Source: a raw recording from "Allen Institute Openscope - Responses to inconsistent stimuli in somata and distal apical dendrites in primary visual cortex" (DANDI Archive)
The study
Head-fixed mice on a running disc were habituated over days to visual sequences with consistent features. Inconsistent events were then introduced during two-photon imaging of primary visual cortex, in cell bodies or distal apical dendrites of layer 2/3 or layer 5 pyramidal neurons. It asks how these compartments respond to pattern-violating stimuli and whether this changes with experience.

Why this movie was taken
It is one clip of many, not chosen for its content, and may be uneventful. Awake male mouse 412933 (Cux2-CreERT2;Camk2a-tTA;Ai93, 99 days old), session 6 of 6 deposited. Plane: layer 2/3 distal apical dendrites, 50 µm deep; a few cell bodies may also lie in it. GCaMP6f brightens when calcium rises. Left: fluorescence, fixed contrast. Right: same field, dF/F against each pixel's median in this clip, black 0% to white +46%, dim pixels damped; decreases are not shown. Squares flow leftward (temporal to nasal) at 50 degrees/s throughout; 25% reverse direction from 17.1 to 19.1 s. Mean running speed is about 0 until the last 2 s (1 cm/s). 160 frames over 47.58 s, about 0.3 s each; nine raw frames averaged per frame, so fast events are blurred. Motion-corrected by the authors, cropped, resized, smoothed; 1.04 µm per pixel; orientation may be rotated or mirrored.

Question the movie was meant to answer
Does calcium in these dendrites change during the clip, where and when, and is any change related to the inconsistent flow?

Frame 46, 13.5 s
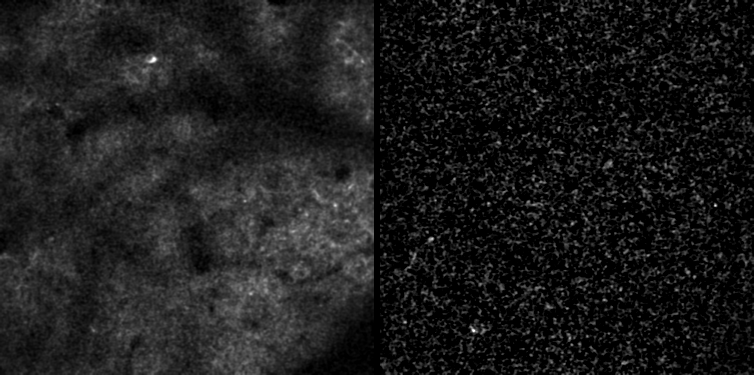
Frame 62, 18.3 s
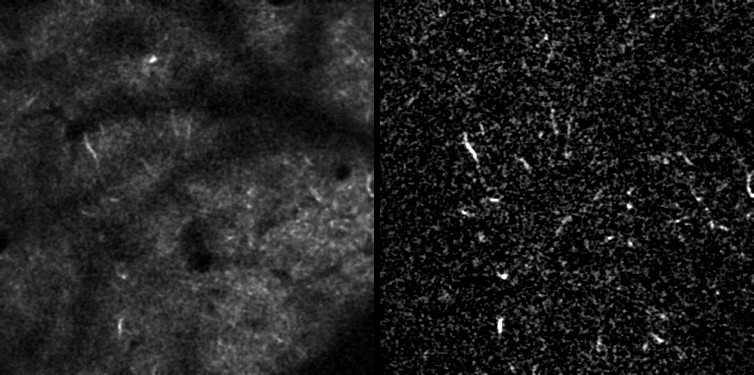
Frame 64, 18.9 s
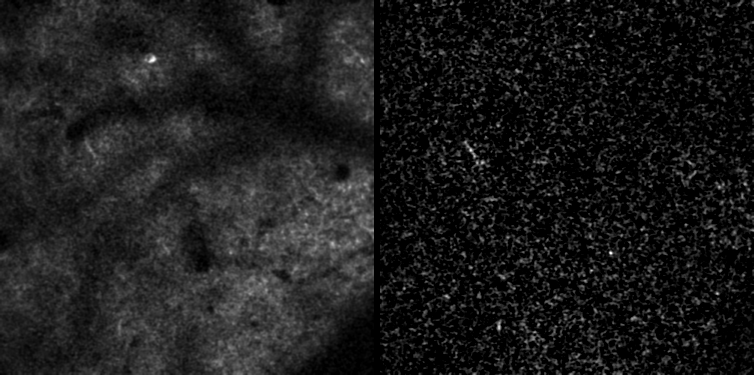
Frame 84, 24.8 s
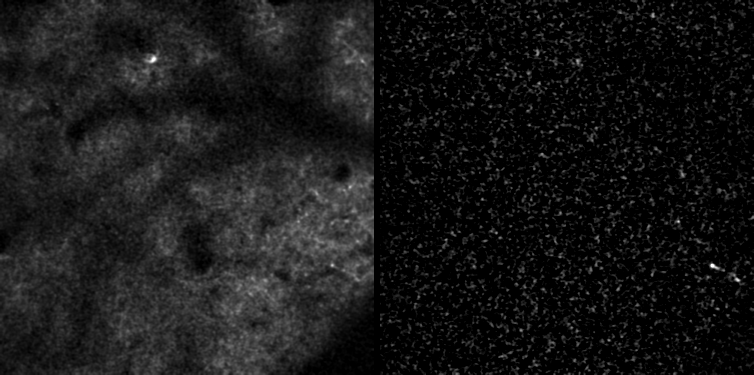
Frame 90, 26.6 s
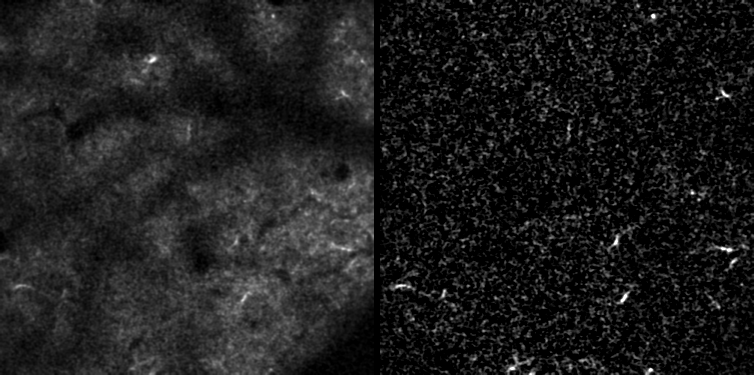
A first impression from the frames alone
The reversal burst differs in composition as well as size, with pieces rarely or never seen elsewhere. The burst unfolds through changing sets. A short forked piece near the dense neuropil is prominent at 17.7 s and is not clearly present at 18.3 s, when a beaded chain in the neuropil, paired puncta and the segment beside the vessel gap dominate. In the sampled frames I find no clear return of the short fork or beaded chain. The fork near the edge, a member of the later broad events at 26.6 and 37.7 s, is not prominent at 17.7 or 18.3 s. A distinct set, if real, would be better evidence for a stimulus-linked response than the site count alone. Sets are seen in frames; specificity is inference from one reversal, and the contact sheets sample only some frames.

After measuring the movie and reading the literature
Flow reversal lights up otherwise quiet dendrite pieces
When a quarter of the moving squares reversed direction, 26 pieces of dendrite in a mouse's visual cortex lit up, 18 of which stayed below threshold for the rest of a 48-second clip, but the pieces may belong to as few as five cells or groups, and a set reserved for reversals is not shown.

The test that matters most, whether the same dendrites fire at other reversals, cannot be run here: this field has one reversal. The nearest available test, merging pieces with the same time profile, leaves only 5 sources, 3 of them unique to the burst, against up to 9 and 5 in other windows (p = 0.05-0.14). A reversal-specific set of neurons is not shown.

What is seen is narrower. Layer 2/3 tufts of this resting mouse flicker through a recurring cast, including a fork near the right edge. About half a second after 25% of the squares reverse, a short fork lights for one frame (60), others follow in frame 61, and frame 62 has the most pieces of the clip, fading by frame 64. Of 26 pieces in the best four-frame window, 18 never reach the criterion elsewhere; at a stricter cut-off, 12. Only 7 of 25 appear in any of six other large events, while five of those events share 10-12 of 15-16, or 6 of 8. The sixth, frames 24-27 in consistent flow, shares 7 of 17, much like the burst. The edge fork, active in about ten other episodes, is silent. Motion and focus do not explain this. The segment by the vessel gap and its puncta are not exclusive: they recur weakly.

At reversal onset, more clip-unique pieces than size predicts are found in 3 of 4 flow movies, this one included: also rec_15962857 and rec_15962836, not rec_15962851. Against a link to reversals, part of the rec_15962857 burst precedes onset, and Gabor violations in rec_15962884 give a similar excess, 17 of 25, with pupil dilation. The same field two days earlier shows none at Gabor violations, though 5 of 26 footprints are active at other times. A joint test favours alignment, p = 0.0004-0.03, weakening to 0.004-0.11 without this movie.

The simplest reading is a visual response by cells poorly driven by the familiar flow. That is inference: tuning was not measured, and chance recruitment of a few rarely active neurons (about 30%) or a general surprise response remain. The source authors already report that layer 2/3 dendrites respond to counter-flow onset (PMC10860604); feature selectivity explains V1 responses to flow halts elsewhere, though not through direction preference (PMC8655498). What is left as new is the membership of one event. Averaging cannot have made the pieces, but a 47.6 s excerpt of a 70-minute session probably overstates their uniqueness. The deposited ROI traces would settle it.

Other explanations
1. Chance spontaneous event of a few seldom-active neurons falling in the reversal (about 30%). For: merged, 5 sources with 3 unique against up to 9 and 5 elsewhere; frames 24-27, in consistent flow, overlap other events about as little (7 of 17); rec_15962851 has its largest unique sets away from the reversal. In rec_15962857 the burst begins at frames 43-44 (about 12.6-12.9 s), before the 13.4 s onset, with running slowing. Against: no other window in this movie reaches the piece-level excess; onset alignment in 2 other flow movies.
2. Threshold effect: weak recurrences missed (partial contribution). For: the left chain recurs weakly; only 13 of 26 pieces would pass z=4 at half their peak, 4 of 26 would pass z=5; unique count falls to 12 of 26 at z<3.5. Against: p stays 0 of the non-overlapping windows with cut-offs 4 or 5 and with the half-peak criterion.
3. Arousal or general surprise, not motion selectivity (about 20% as main cause). For: in rec_15962884 a similar excess accompanies Gabor violations and pupil dilation. Against here: no running and no pupil rise until about 22 s, though averaged over 2 s.
4. Motion or focus shift (under 5%). Against: no negative pieces, small shifts, nearly unchanged texture, graded decay.

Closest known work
Nearest, PMC10860604 (opened, passages): same data set; L2/3 distal dendrites respond to counter-flow onset and flow selectivity is given per ROI. Left as new: single-event membership and its low overlap with ongoing events, in one reversal.
PMC8655498 (opened, passages): 60% of mouse V1 units (615 of 1,019) respond reliably to unexpected flow halts and feature selectivity explains it. Differs: electrophysiology, gratings that stop; preference for other motion directions did not explain those responses, which weakens a direction-selectivity account here.
PMC8376248 (opened, passages): L2/3 somatic ensembles are shared between spontaneous and evoked activity. Differs: somata, repeated stimuli; the low overlap here contrasts with it but rests on one event.
PMC6974354 (opened, passages): L5 tufts in V1 fire as highly correlated whole-tuft events, so several pieces may be one neuron. Differs: L5.
PMC10950248 (search abstract only): model of opposing L2/3 responses to flow perturbation.

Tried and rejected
- Motion, focus or brightness artefact: rejected.
- Composition as a by-product of size: rejected at the level of pieces in this movie, by regression on piece count, size-matched windows, several thresholds, window lengths and exclusion margins. Not rejected at the level of merged sources; merging by time profile is conservative, since synchronous cells are joined. Clip-wide correlation gives 15-22 groups instead, which may split one tuft.
- Averaging and excerpting: averaging nine raw frames cannot create pieces, but it can make events within 0.3 s look simultaneous and hides faster order. The median baseline and noise scaling within the clip penalise often-active pixels and favour rare ones, equally for all windows. 'Unique' means within 47.6 s of a 70-minute session and so is probably inflated.
- Size at onset is sensitive to a one-frame shift in rec_15962851 (p_n 0.00; 0.08-0.25).
- Same field two days earlier, Gabor stimuli (rec_15962845; median images correlate 0.94 after a 2.6 px shift): 5 of 26 burst footprints pass z=5 at some time (random 4%), none in the violation period. Some burst pieces are therefore probably active without flow reversal.
- rec_15962836 (75 µm) could not be registered.

